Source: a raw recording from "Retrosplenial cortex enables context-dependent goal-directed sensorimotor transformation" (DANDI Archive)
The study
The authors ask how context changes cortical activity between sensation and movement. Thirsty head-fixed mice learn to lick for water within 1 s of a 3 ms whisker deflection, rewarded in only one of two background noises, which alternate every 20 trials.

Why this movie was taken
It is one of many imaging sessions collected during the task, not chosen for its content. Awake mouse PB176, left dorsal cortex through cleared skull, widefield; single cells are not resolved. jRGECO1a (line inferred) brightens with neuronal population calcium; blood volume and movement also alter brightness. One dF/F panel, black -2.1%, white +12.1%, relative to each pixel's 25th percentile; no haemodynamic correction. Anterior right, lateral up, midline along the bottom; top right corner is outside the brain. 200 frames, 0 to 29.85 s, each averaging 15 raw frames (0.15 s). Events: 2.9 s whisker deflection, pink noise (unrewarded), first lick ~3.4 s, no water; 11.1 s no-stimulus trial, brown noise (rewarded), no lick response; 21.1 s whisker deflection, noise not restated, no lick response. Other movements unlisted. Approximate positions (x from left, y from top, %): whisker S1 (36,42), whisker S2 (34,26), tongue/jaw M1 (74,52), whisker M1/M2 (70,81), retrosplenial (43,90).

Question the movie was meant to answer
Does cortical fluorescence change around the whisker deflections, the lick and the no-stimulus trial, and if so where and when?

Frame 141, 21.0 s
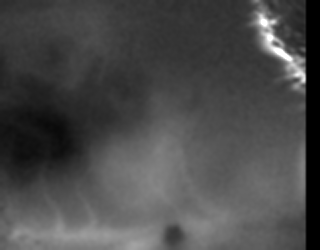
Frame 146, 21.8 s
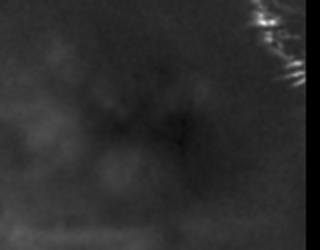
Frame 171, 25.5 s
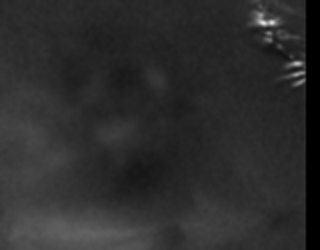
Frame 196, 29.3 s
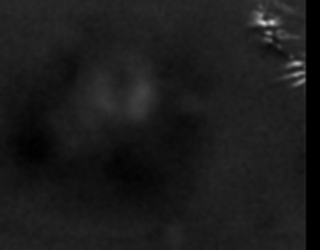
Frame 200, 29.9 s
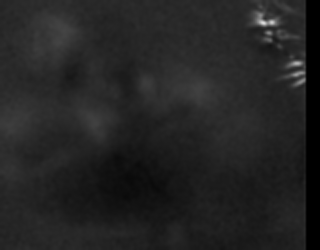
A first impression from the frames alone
A sharply bounded cortical silence grows from a small seed in an awake mouse and rebounds within about 1.5 s. Frames: a small dip near probable tongue/jaw S1 at 27.3 s expands, and by 28.1 s a large territory is below -2% with a sharp border. A focus anterior to whisker S1 and probable visual cortex are raised at the same moment. By 28.7 s the silent territory has rebounded to 3.5-4%. Known: quiet wakefulness includes synchronized pauses in firing. Inference: a local off-period may spread from one area while its neighbours stay active. The brain edge is steady, and blood rarely reverses this fast. The sharp border, the seed and the rebound centred on the seed are more specific than a general idle state.

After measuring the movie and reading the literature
A brief activity drop rolls across resting cortex
In one awake mouse, with no task event under way, brightness of a calcium marker fell for about a second over the front-side cortex, spread backwards and then recovered; fast frontal drops are common in all five calcium movies, but this full sequence was seen once in 22 drops, and nothing here shows that neurons fell silent.

What is missing comes first: no spikes, no blood correction, no face or pupil record and one tdTomato movie. Neuronal silence is therefore not shown, and the cause is inferred.

At about 27.3 s, six seconds after the last whisker stimulus, tongue/jaw sensory cortex dimmed abruptly: from 0 to -1.7% in one frame, then near the -2.1% display floor, then up to +3.5% by 28.65 s. The brain edge moved less than 0.1 px. The dimming covered the lateral front, then its centre moved back and towards the midline while the front recovered, with a recovery gradient of about 10 mm/s.

The first description needs correcting. The patch jumped, mostly refilled in one frame, then regrew; a second, medial patch was already low, and was the larger at frame 184; the border spans 0.7-1 mm posteriorly and is a ramp anteriorly. The black, flat-looking core is display clipping. Averaging 15 raw frames cannot create the dip, but it makes the one-frame jump and the travel coarse: the recovery fit rests on 3-4 frames. Percentile subtraction is fixed in time and cannot create the event, but it sets where zero lies. The event was also picked as the most striking in the clip.

Fast frontal troughs are ordinary: 22 distinct ones in 5 of 5 calcium movies (4 mice). The full sequence of small start, ordered posteromedial recovery and rebound is 1 of 22; three others share the direction with weaker fits. Troughs are fewer than a phase-randomised null predicts (22 v 28.4), so there is no excess of dips. Across the 22 the later peak does exceed the earlier (0.75% v null -0.01, SD 0.23), but this mouse's other five troughs in the clip average -0.3, and the null ignores skew and movement.

Other evidence against a special neural event: one tdTomato dip also gives orderly timing gradients (R2 up to 0.67), and quiet variability over tongue/jaw M1 in tdTomato matches most calcium movies. Those control dips hug the brain edge or outline vessels, unlike this one, and tongue/jaw S1 varies less in the control (0.63 v 1.03-2.29%). Calcium remains likelier than blood.

The source paper averages trials and uses spontaneous activity for correlations only. The nearest paper opened, PMC10592480, shows with the same indicator and blood correction strong low-arousal fluctuations in this same territory. What is left is one traceable travelling trough in one mouse: a new case of a known kind, worth a full-rate look and no wider claim.

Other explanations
1) Propagating local off-period/down-state: for, about 1 s fall, travel and rebound while neighbours are active; against, no spikes, unknown depth, two-step growth, two patches, 1 of 22. About 25% (within the best explanation).
2) Reduced orofacial activity linked to a small unlisted face or tongue movement: for, seed in tongue/jaw S1; against, still edge and no cortex-wide motor rise. About 12%; untested.
3) Blood volume: for, no correction, vessel lines visible around 188-194 though weak in the measured profile; against, over 5% reversal in three frames, and tdTomato patterns are slower, vessel-outlined or edge-anchored. About 7% as main cause; some contribution likely.
4) Motion, focus or stray light: for, tdTomato has large anterior-lateral edge dips (85-92, 115-121, 143-156), and one such event gives recovery and onset gradients with R2 up to 0.67, so a gradient alone does not prove neural travel; against, edge shift under 0.1 px and a trough that leaves the edge. About 5%.
5) Spreading depolarisation: under 1%; far too fast and brief (established knowledge).

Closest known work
NEAREST: PMC10592480 (Shahsavarani et al., Cell Rep 2023; opened in passages). Awake head-fixed Thy1-jRGECO1a mice with haemodynamic correction: strong fluctuations in quiet rest, largest in anterior lateral frontal, lateral somatosensory and visual cortex, growing as arousal falls, invisible in trial averages; slow-wave-type activity suggested. Same indicator, territory and kind of fluctuation. Left as new: one example of a trough with a traceable start, posteromedial recovery and local rebound; the passages read do not isolate such fronts.
PMC10015011 (opened in passages): awake voltage imaging with many local waves, apparent speeds peaking near 3 mm/s and large waves at 20-40 mm/s; differs in sensor and in not following calcium dips.
PMC9876570 (opened in passages): awake deactivations around hippocampal ripples, local awake down-states discussed, strongest in retrosplenial cortex; also warns such dips need not be down-states.
PMC5444901, PMC5401891, PMC4686423, PMC10689494: abstracts only; down states in quiet wakefulness, slow waves in resting wakefulness, locally induced slow waves, human local wake slow waves with reduced firing.

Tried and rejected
Rejected: edge motion as cause; clipping as the whole effect; one smooth expansion; a stereotyped direction across events; excess of dips over rises or over a random null; a clean rhythm in the last 8 s. The earlier count of 30 troughs treated minima within an event as separate; merged, it is 22. The absolute-threshold detector of a check failed in some movies, including tdTomato, where regions merged across all frames. tdTomato also triggers the area detector. Growth per event in a check depends on a three-frame baseline and a 1% cut. Not runnable: haemodynamic correction, full-rate raw timing, spikes, pupil and face tracking, and a larger set of tdTomato movies (one available).

